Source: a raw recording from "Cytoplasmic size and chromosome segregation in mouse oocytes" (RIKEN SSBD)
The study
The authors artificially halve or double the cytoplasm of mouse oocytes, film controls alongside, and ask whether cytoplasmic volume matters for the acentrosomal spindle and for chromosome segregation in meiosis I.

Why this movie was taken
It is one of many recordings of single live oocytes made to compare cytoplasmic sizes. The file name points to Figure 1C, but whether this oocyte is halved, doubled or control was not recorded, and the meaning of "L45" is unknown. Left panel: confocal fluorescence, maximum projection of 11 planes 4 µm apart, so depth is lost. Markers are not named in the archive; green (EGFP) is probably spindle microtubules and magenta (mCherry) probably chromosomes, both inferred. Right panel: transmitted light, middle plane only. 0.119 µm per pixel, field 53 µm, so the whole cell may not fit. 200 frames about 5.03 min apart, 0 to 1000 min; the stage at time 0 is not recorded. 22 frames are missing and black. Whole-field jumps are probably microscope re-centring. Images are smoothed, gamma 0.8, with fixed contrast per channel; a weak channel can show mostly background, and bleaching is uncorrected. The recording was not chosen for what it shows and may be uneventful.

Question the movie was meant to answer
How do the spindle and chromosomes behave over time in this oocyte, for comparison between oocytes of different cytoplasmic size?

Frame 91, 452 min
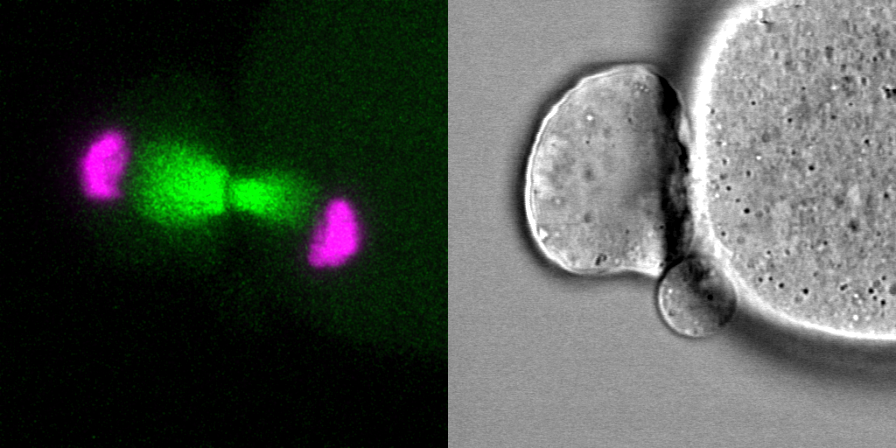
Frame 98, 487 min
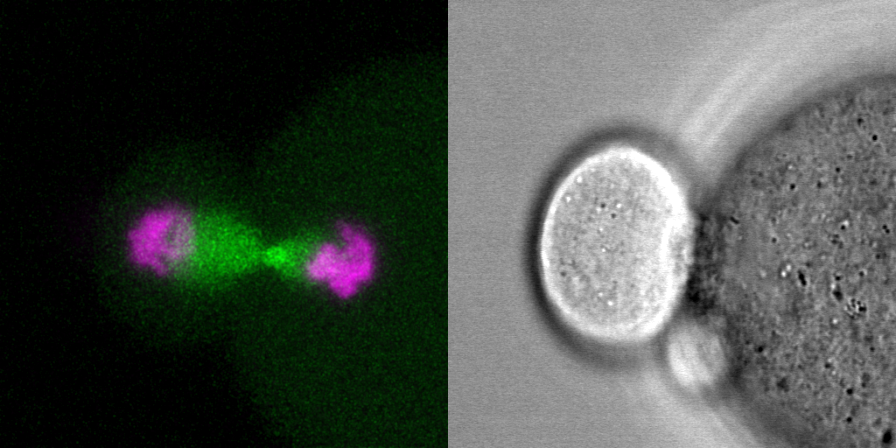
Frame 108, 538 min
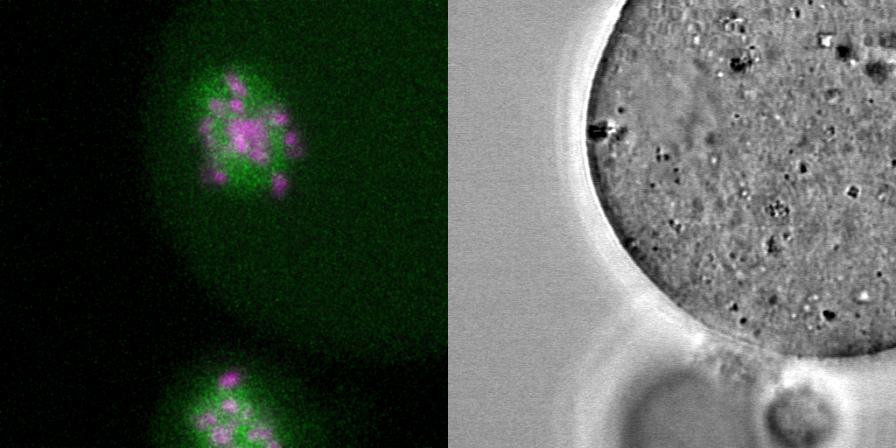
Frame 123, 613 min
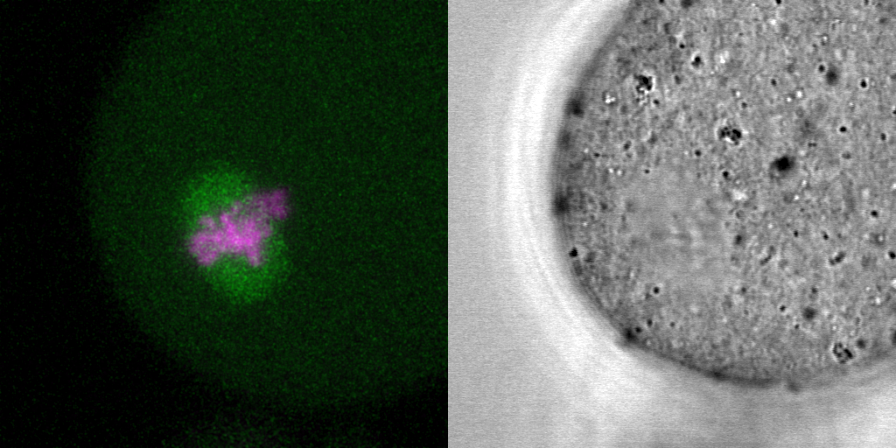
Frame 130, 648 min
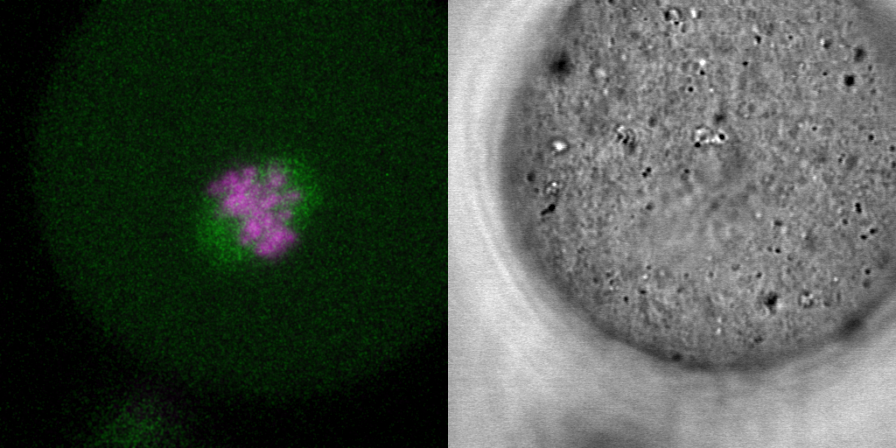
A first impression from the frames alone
The polar body runs an M-phase-like programme in step with the oocyte, loosening its chromosomes over its own microtubule array. Frames: at 513 min both cells hold loosening chromosome sets on dense microtubule signal. At 538-543 min the polar body shows separate chromosome bodies scattered over microtubules while the oocyte does the same. Notes from 553 and 563 min report no polar body plate when the oocyte is already ordering its spindle. Established knowledge: Mos-MAPK and rebounding Cdk1 drive meiosis II entry in the oocyte. Inference: enough of this activity was partitioned into the polar body to restart assembly, but something needed for bipolarity or alignment may be limiting there. The two cells form a natural pair that shared one cytoplasm minutes earlier but differ greatly in volume, which bears directly on the study's question.

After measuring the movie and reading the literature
Polar body builds a microtubule array beside its egg
In two mouse egg cells, the tiny first polar body loosened its chromosomes over its own microtubule array about 5 to 20 minutes after the egg did, and in one of them it briefly made a two-ended spindle with a partial chromosome plate before losing it again.

The tests that would show a cause, kinase sensors, separate z planes and a set of polar bodies of known treatment, cannot be run on these files. What follows is description.

A mouse oocyte leaving meiosis I goes straight into meiosis II. In 2 of 2 scorable pairs, from four movies opened, its first polar body starts down the same road. In the main movie both chromosome sets are compact to frame 100 and have loosened by frames 103-104: rms radius reaches 3.53 µm in the oocyte and 3.65 µm in the polar body. The polar body trails by about one frame, being still plate-like with 5 intensity peaks when the oocyte shows 11. Separate bodies then overlie dense microtubules in both cells. The polar body is cut by the edge from frame 107 and gone from 114, before the oocyte is clearly bipolar. The reported lack of a plate is missing data.

In L30 the tracker moved to the polar body and stayed with it about seven hours. It loosened about 20 min after its oocyte and kept condensed, separate chromosomes on microtubules for about 480 min. Around 640-730 min the array looked bipolar, up to about 29 µm long, with a central plate and a few chromosomes near each pole. It then shortened to 16-18 µm and the chromosomes dispersed without anaphase or cleavage. This is one polar body. My numerical plate measure did not separate those frames from some others, and the array had lengthened and shortened before, so the plate is a visual reading. The body stretched with the spindle, and confinement or light damage could explain the collapse.

L11 is too blurred to score, though its polar body plate is still compact when the oocyte's has loosened; L20 lost its oocyte's polar body.

Projection can lay chromosomes over microtubules at other depths and blur counts. It is unlikely to produce loosening followed frame by frame, but attachment is not shown.

The M-phase-like reading is well supported as description. That Cdk1, Mos or MAPK drives it is untested. That a bipolarity or alignment factor is limiting is not supported, since the only polar body followed achieved a bipolar array and partial plate. Small volume is also untested; the L30 polar body is if anything larger than L45's.

The source paper beyond its abstract could not be read. The nearest paper opened, PMC7253481, shows rapid bipolar spindle re-formation in the oocyte with similar markers. What remains as new, relative to passages read, is the polar body's own timing and one transient spindle. Metaphase-like polar body chromosomes are, from memory, long known, so I rate this a new case of a known kind.

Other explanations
1. Chromatin fragmenting or decondensing in a dying PB: about 10% for L45, where follow-up is only about 50 min. Against: discrete oocyte-like bodies and a dense array; L30 shows about 480 min without lysis. For: L30 PB blebs and deforms at frames 110-117 and ends disordered.
2. Leftover midzone microtubules rather than a new array: about 20% at frames 103-104, about 10% later in L45; unlikely for L30's long bipolar array. New nucleation was not measured.
3. Projection, defocus or edge artefact: under 5% for loosening; it does account for the missing plate in L45, and could make the L30 plate look tidier than it is.
4. A missing bipolarity or alignment factor: about 15%; L30 speaks against it as a general rule but n=1.
5. The L30 figure is a failed anaphase II rather than failed congression: about 15%. Against: one central group throughout, polar chromosomes separate already at frames 132-134, no cleavage.
6. PB shape changes or confinement, or light damage, stretch and collapse the L30 spindle: about 35%; body and spindle elongate together.

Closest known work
Nearest opened: PMC7253481, same laboratory, EGFP-Map4/H2B-mCherry live imaging, rapid bipolar MII spindle re-formation in the oocyte, MII cytoplasm supports bipolarity. Left as new relative to passages read: the polar body itself, its timing, and the L30 transient spindle.
PMC6680117 (opened): anaphase I to metaphase II timings in oocytes; calls the first PB 'deteriorating', does not follow it in passages read.
PMC6168559 (opened): PB size, Cdk1 inactivation, Mos depletion; no PB spindle in passages read. It cites Elbaz 2010 (not opened; title only): ECT2 depletion blocks PB extrusion and gives oocytes with two metaphase II spindles, which is related but in undivided cytoplasm.
PMC3256179, PMC3690527 (opened): symmetric MI divisions; no MII assembly in both daughters in passages read.
PMC3179692 (opened): PBs 'designed for apoptosis'.
PMC7169912, PMC10167372 (opened): PB genome transfer; the latter says most mouse first PBs are naturally apoptotic. PMC5539348 not available.
From memory only, untested: fresh mouse PB1 holds condensed metaphase-like chromosomes, can replace the oocyte set, and may divide.

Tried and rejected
'PB never aligns': censored in L45, contradicted by L30.
Exact synchrony: not found; about 5 min lag in L45, about 20 min in L30, and in L11 the PB set is still a compact plate at frame 130 when the oocyte's has loosened.
A plate measure: the fraction of chromosome pixels within 3 µm of the median along the axis did not single out the plate. It was 0.59-0.66 at frames 133-145 and 0.81 at 151, but also 0.66 at 121 and 0.65 at 154-157. The plate and polar chromosomes rest on visual reading.
Unique elongation: the L30 array also reached about 22 µm at frames 115, 118 and 130, and shortened to about 17 µm between, so lengthening is repeated and not one ordered step.
Spindle lengths use a fixed brightness threshold, which inflates brighter PB arrays; at the same threshold L30's MI spindle was about 21-25 µm.
L20 as a control: tracking jumped to a neighbour near frames 110-113.
Volume scaling and chromosome counts: not attempted. Brightness between movies: not comparable. PB sizes from a check are approximate (diffuse green, watershed). Ten searches (7, 8, 10, 11, 17, 18, 21, 22, 23, 26) returned mostly generic oocyte papers, so failing to find a match is weak evidence.

